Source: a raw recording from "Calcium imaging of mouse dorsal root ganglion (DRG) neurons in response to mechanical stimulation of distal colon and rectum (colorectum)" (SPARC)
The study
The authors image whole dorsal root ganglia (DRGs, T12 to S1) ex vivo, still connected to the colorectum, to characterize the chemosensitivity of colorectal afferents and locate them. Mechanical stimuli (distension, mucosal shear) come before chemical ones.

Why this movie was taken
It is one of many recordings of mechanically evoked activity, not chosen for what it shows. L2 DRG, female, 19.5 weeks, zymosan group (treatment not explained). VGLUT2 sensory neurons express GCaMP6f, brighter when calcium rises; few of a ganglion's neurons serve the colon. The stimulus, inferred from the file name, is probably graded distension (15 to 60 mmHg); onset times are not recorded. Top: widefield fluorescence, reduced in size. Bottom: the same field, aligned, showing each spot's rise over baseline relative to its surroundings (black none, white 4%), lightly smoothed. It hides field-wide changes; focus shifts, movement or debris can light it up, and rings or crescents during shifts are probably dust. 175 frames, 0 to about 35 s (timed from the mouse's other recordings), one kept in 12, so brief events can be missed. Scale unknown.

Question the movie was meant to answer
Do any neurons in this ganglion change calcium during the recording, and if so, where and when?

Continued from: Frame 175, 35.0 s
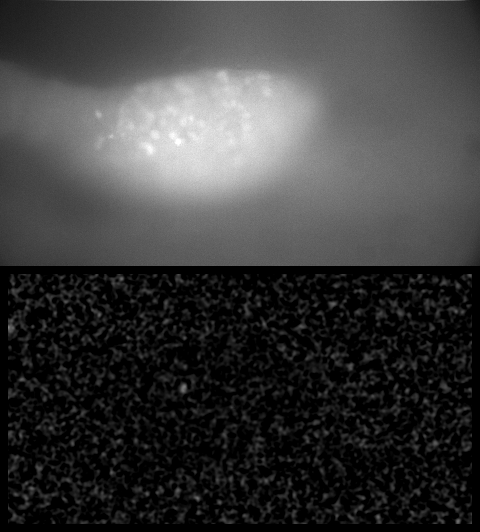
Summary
Colorectal afferents turn stretch of the gut wall into spikes. Where spikes invade the soma in the ganglion, calcium enters through voltage-gated channels and GCaMP6f brightens. In this L2 ganglion most VGLUT2 somata in focus stayed quiet from 0 to 35 s.

The ganglion moved as a whole four times, from about 6.2 to 11.5, 13.1 to 17.5, 19.3 to 24.1 and 25.7 to 31 s, by roughly 4, 8, 35 and 70% of a soma width. The other distension recording of this ganglion repeats this series within about half a second. The published protocol of this group uses four rising steps of 5 s (PMC6513768), so the displacements probably mark 15, 30, 45 and 60 mmHg. Arcs, rings and a lower-border band came and went with the larger ones, in both recordings, and are dust, camera pattern and a tilting edge.

Against this background one upper cell fired a burst during the second displacement, a cell just above the brightest pair slowly brightened from about 18 s to the end, and two diffuse patches suggest deeper neurons.

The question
Yes, a few neurons probably changed calcium. The clearest is a dim cell in the soma-rich upper part: it rose from 14.7 s, peaked near 15.5 and 16.7 s at about 2% and was nearly back to baseline by 18 s. The same spot has a transient in the other distension recording, so it is very probably a neuron.

The second, just above the brightest pair, emerged at about 18 s with the tissue at rest, stood near 1.5% at 24 to 25.7 s and a little over 2% at 31 to 35 s. Dust overlapped it during the large displacements but does not explain it: the other distension recording moved alike and shows no patch there.

Deep cells are likely near the tapering end (13.3 to about 17 s) and possible below the brightest pair (about 22 to 25.3 s, perhaps again from 25.7 s). Both lack a resolved soma.

No widespread response appeared. Movement, haze and skipped frames could hide weak or brief activity. Stimulus times are inferred from tissue movement, not recorded.

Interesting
1. The burst cell fired during the second displacement here and during the third in the other distension recording, yet stayed silent at the larger ones. A graded stretch afferent should keep responding at higher pressure, so this may be a variable or rapidly adapting response, or spontaneous firing. Repeat the steps several times with logged pressure and count how often, and at which step, it fires.

2. The cell above the brightest pair rose slowly and did not fall when either large displacement was released. That fits low-rate ongoing discharge or a slow rise in resting calcium better than a distension response; a speck or a shift of that cell into focus is less likely. Image it longer without stimulus, then block spikes with tetrodotoxin plus a blocker of resistant sodium channels, in zymosan and control mice.

3. The diffuse patch near the tapering end began within about 0.3 s of the second displacement, and the same place brightens in a flow recording of this ganglion. It may be a deep neuron answering both stretch and flow, or firing spontaneously. Focus deeper or use optical sectioning, and test both stimuli on the same cell.

